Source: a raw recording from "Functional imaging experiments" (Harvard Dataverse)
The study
Two-photon imaging of one mushroom body output neuron type (MBON03, MBON04 or MBON22) in 27 head-fixed adult female Drosophila on an air-supported ball, each in five 5-min trials: alone, before, during, 1 h after and 2 h after a second fly entered the arena.

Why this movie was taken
It is trial 4 of 5 for an MBON04 fly, probably group-housed (inferred from "gro"), with the second fly still present; the fly's alone trial is its control. Neurites express GCaMP6s and tdTomato. Top, green: GCaMP6s. Middle: GCaMP6s dF/F, black (0 or less) through purple and orange to pale yellow (2 or more); F0 is each pixel's 20th percentile. Bottom, magenta: tdTomato, calcium-insensitive. All show one field, a single plane; 0.311 µm/pixel, orientation unknown. 300 frames, 1 s apart, each averaging 8 raw frames. Aligned and smoothed; exposed edges are filled by reflection. Focal drift, deformation and bleaching are uncorrected, so changes shared with tdTomato may not be calcium. No timed stimulus; walking and encounters are not shown. The authors excluded the first minute because of a possible effect of laser onset.

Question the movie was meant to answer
Does calcium in MBON04 neurites change over the trial, where and when, and is any change independent of tdTomato?

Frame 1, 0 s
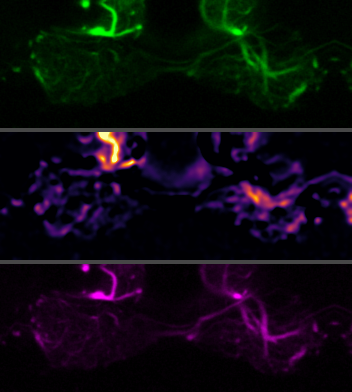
MBON04 is one of the mushroom body's output neurons. In the published mushroom body map it is the bilateral glutamatergic β'2mp cell, whose dendrites collect Kenyon cell input in the medial lobe and whose axons reach the protocerebrum on both sides. Dopamine normally reweights that Kenyon cell input with experience, and related MBONs bias a fly toward approach or avoidance. Here the question is whether the neurites' calcium, a proxy for spiking and synaptic drive, shifts over five minutes with another fly present, though no single encounter can be timed.

Both markers outline two fine arbors, thick neurites joining them, and thin processes crossing between the sides. I can't assign dendrite or axon from this plane alone. GCaMP6s already stands well above its own later low level in patches: dF/F is near the top of the scale in one curved thick neurite, intermediate in branches of the opposite arbor, and weak in most fine processes and the crossing fibres. Such patchiness is hard to explain by uniform bleaching alone and may reflect raised calcium at the start. However, a response to laser onset or focal drift could also produce it, and tdTomato in one frame cannot separate them. The faint midline haze lies where tdTomato is nearly absent, so it is weak evidence of neurite activity.

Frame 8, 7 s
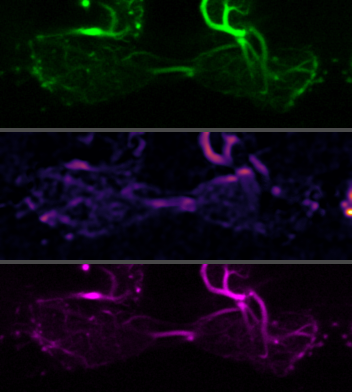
MBON04's fine arbors took up calcium in the first seconds and were losing it again by 7 s, while the brain moved through the imaging plane. Diffuse GCaMP6s climbs in both arbors to a peak at about 2-4 s, roughly 15% above its level at 0 s, and falls back by 7 s, although tdTomato there stays within a few per cent. A burst of Kenyon cell drive or spiking could do this. An effect of laser onset is at least as likely, because in this fly's other trials, the alone trial included, the arbors also begin high and then fall.

The thick neurites tell a different story. The curved neurite that stood out at the start fades in tdTomato as well as GCaMP6s, while its counterparts on the opposite side and a thick process crossing the midline brighten in both. Most of this switch happens between 6 and 7 s, after the pattern drifted partway and briefly returned near its starting state at 5 s. Such back-and-forth fits tissue displacement, probably from the fly's own movements. The curved neurite's strong dF/F therefore need not mean calcium: a neurite in focus only briefly has a low F0, which inflates it.

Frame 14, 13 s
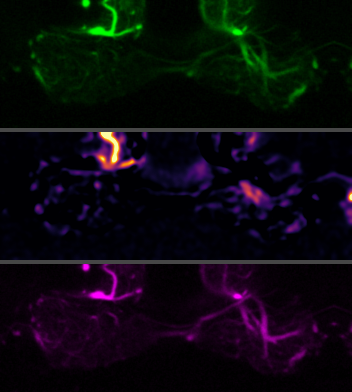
MBON04's fine arbors keep losing calcium, while its thick neurites are only displaced through the focal plane. The view holds nearly steady from 7 to 9 s, slides gradually over 10-12 s, then jumps by 13 s, where the curved neurite and its side branch return in tdTomato as well as GCaMP6s and the opposite thick neurites and crossing process fade in both. Real calcium entry would leave tdTomato unchanged. The tissue has probably relaxed back to its starting depth, perhaps as the fly's posture changed.

That return makes a useful test, because tdTomato looks nearly identical at 0 and 13 s. At the same depth the fine arbors' GCaMP6s is about 10-20% lower at 13 s while their tdTomato is unchanged within about 1%; the thick neurites keep almost the same ratio. Calcium in the arbors has therefore probably fallen, either because early Kenyon cell drive faded or as the fly adapted to laser onset. Bleaching of GCaMP6s alone should also have dimmed the thick neurites. The midline haze returns too, and its faint tdTomato follows it step for step, so it belongs to depth rather than to calcium.

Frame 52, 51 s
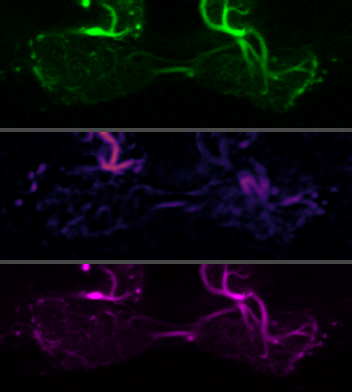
MBON04's fine arbors sank to a deep calcium low from about 20 to 40 s and then recovered sharply, peaking near 48 s. Relative to tdTomato, which barely changes there, their GCaMP6s falls to about three quarters of its usual level, lowest near 28-34 s; the descending neurite, the thin fibres and the crossing process dip as well. Between 38 and 48 s, at similar depths, GCaMP6s rises by about a third in the arbor on the curved neurite's side and by over a quarter in the opposite one, with tdTomato within about 1%. Part of the rise has faded by 51 s. A pause and return of Kenyon cell drive or spiking could explain this, and bleaching cannot, since the signal comes back. It lies in the first minute the authors excluded, so recovery from a laser-onset effect is a strong alternative; this fly's other trials also decline early, but less deeply.

The brain meanwhile swings back and forth in depth every few seconds. The curved neurite and midline haze return in both markers near 16, 19, 26, 32 and 38 s, and the opposite thick neurites in between. These larger dF/F changes need no calcium.

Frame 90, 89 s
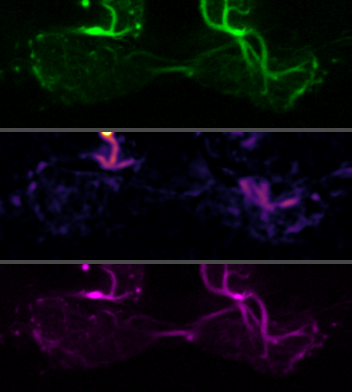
MBON04's fine arbor beneath the thick opposite-side neurites probably took up calcium from about 67 to 74 s. The brain keeps swinging in depth, bringing the curved neurite into focus near 60, 62, 67 and 72 s, but it passes through almost the same plane at 57, 64 and 70 s, so these moments can be compared. GCaMP6s in that arbor is nearly the same at 57 and 64 s and 17-19% higher at 70 s, while tdTomato differs by 1-2%. The arbor on the curved neurite's side gains only about 5-8%. A burst of Kenyon cell input or spiking could explain this, more strongly on one side, and the close match makes tilt an unlikely cause. It falls after the first minute, but no encounter can be tied to it.

The signal has gone by 75 s, returns briefly near 79 s and is low in both arbors from 83 to 87 s, rising again by 89 s. The curved neurite's dF/F at 76-89 s comes and goes with depth in both markers, with a trace of midline haze at 88-89 s. The last of the 48 s rise had faded by 57 s.

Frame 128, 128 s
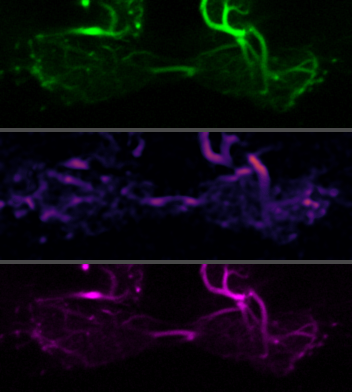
MBON04's fine arbors probably took up calcium several times, first in both arbors from 96 to about 100-103 s, while the brain swept back and forth in depth. The sweeps take only a few seconds and pass through a continuous range: the curved neurite is in focus at 89, 103, 115 and 122 s, the opposite thick neurites and crossing process at 96 and 128 s. Repeated small movements of the fly could do this, though none are shown.

The returns allow comparison at similar depths. Both arbors are low at 94-96 s and about a fifth higher by 100 s relative to tdTomato. From 89 to 103 s, at nearly the same depth, GCaMP6s is 14% higher in the arbor on the curved neurite's side and only 3% higher in the opposite one, with tdTomato up 2% in both; the signal is gone by 107 s. At 115 s the opposite arbor is the stronger, and at 128 s it is again clearly above its level at 96 s. Varying Kenyon cell drive or spiking could explain this, and it makes the 70 s rise more plausible. The match between 96 and 128 s is less close, so displacement may contribute there.

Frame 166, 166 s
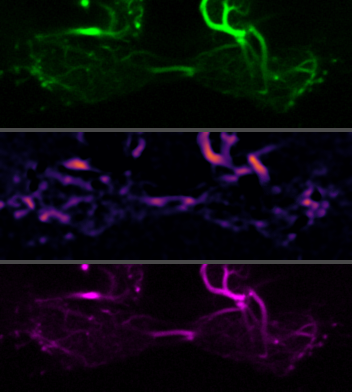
MBON04's opposite-side fine arbor probably held raised calcium from about 137 to 147 s and lost it by 153 s, with only a weaker change on the curved neurite's side. The brain keeps sweeping through depth every few seconds, so the curved neurite and the thick opposite-side neurites alternate in focus in both markers. Relative to tdTomato, GCaMP6s in the opposite arbor reaches 12-15% above its usual level at 138-139 and again at 145 s, and at a depth close to that of 139 s it is back to its usual level at 159 s. The arbor on the curved neurite's side dips to about 10% below at 134 s and is only modestly raised near 145 s. Kenyon cell drive or spiking stronger on one side could do this. At 147 s the diffuse dF/F covers both arbors, but the gain over 160 s is only about 5% beyond tdTomato, so that bilateral comparison is weak.

The opposite arbor's haze of 128 s is mostly gone by 153 s and nearly absent at 166 s, although the thick neurites and crossing process gain dF/F. Its calcium probably fell. The small patches recurring at 128, 153 and 166 s are better explained by depth.

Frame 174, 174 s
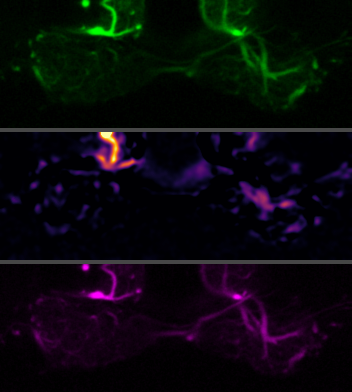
MBON04's fine arbors lose calcium here, reaching at about 171-172 s one of their lowest levels since the first minute, and most clearly on the opposite side. At 166 and 171 s the plane is similar, with thick opposite-side neurites and crossing process in focus both times. Between them GCaMP6s drops by 11-16% across the opposite arbor and 8% in the other, while tdTomato falls only 1-4% and the thick neurites keep the same ratio of the two markers. A lull in Kenyon cell drive or spiking would explain it.

The brain goes on moving through depth, second by second much as in earlier stretches. The plane holds at 166-167 s, slips toward the curved neurite by 169 s, is nearly back by 171 s, then swings further the other way by 174 s. There the curved neurite and its side branch sharpen in tdTomato as well as GCaMP6s, while the opposite thick neurites and crossing process fade in both. Their near-maximal dF/F therefore need not mean calcium entry, and the midline haze returns with that depth once more. The fly's own movements probably cause these swings. The patches at 174 s mostly follow neurites newly in focus.

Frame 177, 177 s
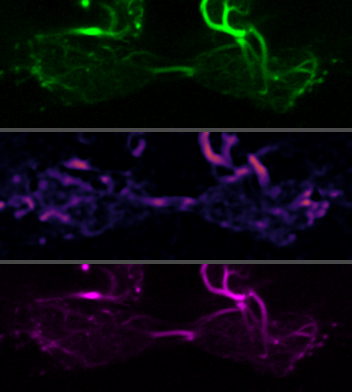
MBON04's fine arbors took up calcium within two seconds from about 176 s, on both sides, while the brain swung back through depth. Over three seconds the curved neurite and its side branch fade in tdTomato as well as GCaMP6s, while the opposite thick neurites and the midline part of the crossing process sharpen in both. Their dF/F gains, and the loss of the midline haze by 176 s, therefore need no calcium change. The brighter patches at the outer arbor margins mostly follow small branches newly in focus.

The diffuse signal is different. It is almost absent at 175 s, appears in both arbors at 176 s and is stronger at 177 s, when the plane lies almost exactly where it was during the lull at 172 s. Compared with that moment, GCaMP6s is 18% higher in the arbor on the curved neurite's side and 25-28% higher across the opposite one, while tdTomato differs by 1-4% and the thick neurites hardly change. Refocusing cannot readily produce that. Kenyon cell drive shared by both sides could raise both within a second or two, as GCaMP6s allows, although spiking from another input would look the same.

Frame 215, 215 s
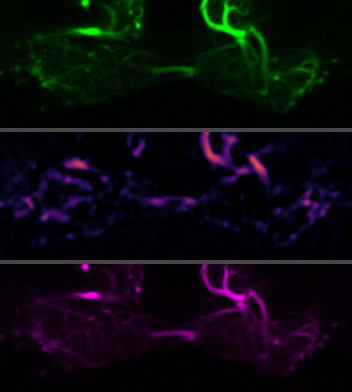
MBON04's arbor on the curved neurite's side takes up more calcium after 177 s, peaking near 181-182 s and staying raised until about 192 s, while the opposite arbor slips back. At 181-182 s GCaMP6s on the curved neurite's side is about 17% above its usual level relative to tdTomato, against 4% on the other side, and at 190-191 s the opposite arbor is already 4-8% below while its partner is still 2-11% above. Both are low or nearly so by 196 s; the curved neurite's side rises again briefly near 199 and 204 s. A bilateral onset followed by unequal persistence suggests that drive from Kenyon cells, or inhibition, can differ between the sides.

By 215 s the rise of 177 s is lost. The thick opposite-side neurites, crossing process and outer branches look nearly the same in tdTomato at both times, yet arbor GCaMP6s is 9-13% lower at 215 s with tdTomato within about 3%. The thick neurites' dF/F is slightly higher at 215 s, so uniform bleaching is unlikely to explain the loss. The brain kept moving, with the curved neurite back at 183 and 202 s, and depth still governs the thick neurites.

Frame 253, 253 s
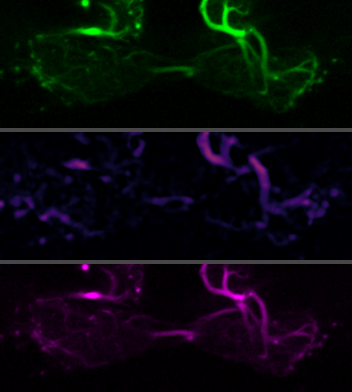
MBON04 probably raised calcium across both fine arbors from about 220 s, most strongly at 226-231 s, and lost it by 239 s. The depth match is good at 215, 232 and 239 s, when the thick opposite-side neurites and crossing process look nearly the same in tdTomato. From 215 to 232 s GCaMP6s rises 13% in the opposite arbor and 6% in the other; by 239 s it is down about 10% in both, with tdTomato within about 1%. At 228 s the plane lies further along, so part of the broad dF/F there is better focus. Shared Kenyon cell drive could produce this bilateral rise. GCaMP6s usually decays within a few seconds, so a signal held for over ten seconds suggests continuing activity rather than one burst.

Depth swings at 221 and 247 s bring back the curved neurite; the arbors are quieter at 247 than at 221 s. By 253 s the thick neurites' dF/F is well below that at 215 s, but their tdTomato is lower by a similar proportion and the ratio of the two is no lower. They are less sharply in focus, and nothing suggests that their calcium fell.

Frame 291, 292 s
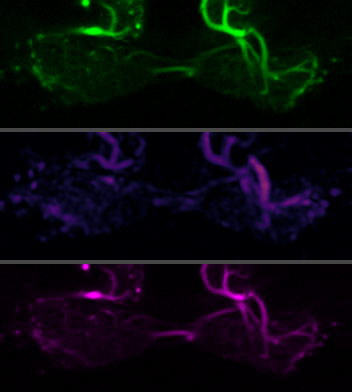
MBON04 raised calcium across both fine arbors from about 288 s, the largest rise since the first minute. The plane is almost the same at 286 and 291 s, yet GCaMP6s gains about 30% in the arbor on the curved neurite's side and 18% in the opposite one, while tdTomato stays within 2%. The earlier, intermediate depth of 259 s also recurs at 292 s, and there GCaMP6s is 13-16% higher although tdTomato is slightly lower. The rise comes first and strongest on the curved neurite's side, at 290 s, and extends into the thin crossing fibres. Bleaching cannot produce such a late increase, and Kenyon cell drive reaching both sides would suit it.

A smaller rise came before. The opposite arbor climbs from a low at 258 s to a peak near 275 s and is still raised at 278 s, when its partner is not; GCaMP6s gains far more than tdTomato, though the depth match is only rough. Both arbors are low again by 286 s. The thick neurites and crossing process regain strong dF/F at 272 and 286 s while the curved neurite fades, as depth predicts. Without encounter times, none of these rises can be assigned to the second fly.

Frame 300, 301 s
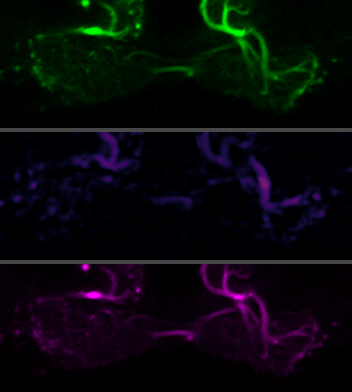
MBON04's fine arbors rose once more at about 297-298 s and had lost most of that calcium by 301 s. After the peak near 290 s the diffuse signal eased by 295 s, then climbed again in both arbors by roughly 5-10% relative to tdTomato, and fell over the last three seconds. The brain kept swinging, bringing the thick opposite-side neurites into focus at 294 s, the curved neurite and midline haze at 296 s, and the thick neurites again at 298-300 s. By 301 s it was back at the intermediate depth of 292 s, with nearly the same tdTomato pattern. Between those two moments arbor GCaMP6s drops 10-13% while tdTomato drops only 1-3%, and nine seconds is too short for bleaching. This supports a real rise at 292 s. Repeated bursts of Kenyon cell drive or spiking could keep the arbors raised for about ten seconds.

The thick neurites and crossing process show no such transient. Their dF/F is higher near 298-299 s than at 294 or 300 s, but tdTomato is higher by the same proportion, so they were simply in better focus. Nothing here ties the arbor signal to the second fly.

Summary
MBON04, in the published map the bilateral glutamatergic β'2mp output neuron, collects Kenyon cell input through sparse dendrites and sends dense axons to both sides (PMC4273437). GCaMP6s reports calcium from its synaptic drive and spiking; the fine arbors here may include axon terminals as well as dendrites.

The most conspicuous changes were mechanical. The brain swept through a continuous range of depths every few seconds, from planes with the curved neurite in focus (0, 13, 174 s) to planes with the opposite side's thick neurites and the midline-crossing process (166, 215 s). Both markers followed these sweeps, probably driven by the fly's own movements.

Beneath this, GCaMP6s in the fine arbors changed without tdTomato. It was high at 2-4 s, sank to about three quarters of its usual level at 20-40 s and recovered by 48 s. Later rises, of some 10-30%, came near 70, 100, 138-145, 177-192, 220-236, 275 and 288-298 s, with lows at 83-87, 96, 107, 172, 247, 258 and 286 s. The arbors were falling again at 301 s.

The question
Yes, with limits. Calcium in the fine arbors, and more weakly in their thin fibres, changed as transients rather than a steady trend. The best evidence comes from nearly identical depths: 57 and 64 against 70 s, 172 against 177 s, 215, 232 and 239 s, and 286 against 291 s. In these, arbor GCaMP6s moved by about 5-30% while tdTomato moved by 4% or less, and the thick neurites hardly changed. The thick neurites' dF/F, including its peak at 298 s, followed depth in both markers, as did the midline haze. The early fall and recovery is the largest change but lies in the excluded first minute; all five trials of this fly begin high and fall, so laser onset is a likely cause. Nothing shows a response to the second fly: encounters are not timed, and the fly's alone trial fluctuates at least as strongly.

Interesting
1. The two arbors usually rose and fell together (correlation about 0.6 after allowing for depth), most clearly at 48, 177, 228 and 292 s. This could mean shared Kenyon cell drive, or each cell's axon reaching both sides. I am fairly sure of the co-rise, unsure of its cause. Volumetric imaging while silencing Kenyon cells on one side would test this.

2. The arbors sometimes differed: the curved neurite's side was higher at 103, 181-192 and 290 s, the opposite one near 70, 138 and 275 s. Close depth matches at 70 and 103 s make tilt an unlikely cause there. Local input or inhibition of terminals could do it; because MBON04 projects bilaterally, it need not mean that the two cells fire separately. Labelling one cell alone would tell.

3. Arbor calcium showed no relation to how much the brain was moving in depth (correlation near zero), although dopamine neurons of the mushroom body follow walking bouts (PMC10168698). A simple locomotor signal on this time scale is therefore unsupported, but depth motion may be a poor measure of walking. Synchronised ball tracking and fast volumes, with and without the second fly, would test it.

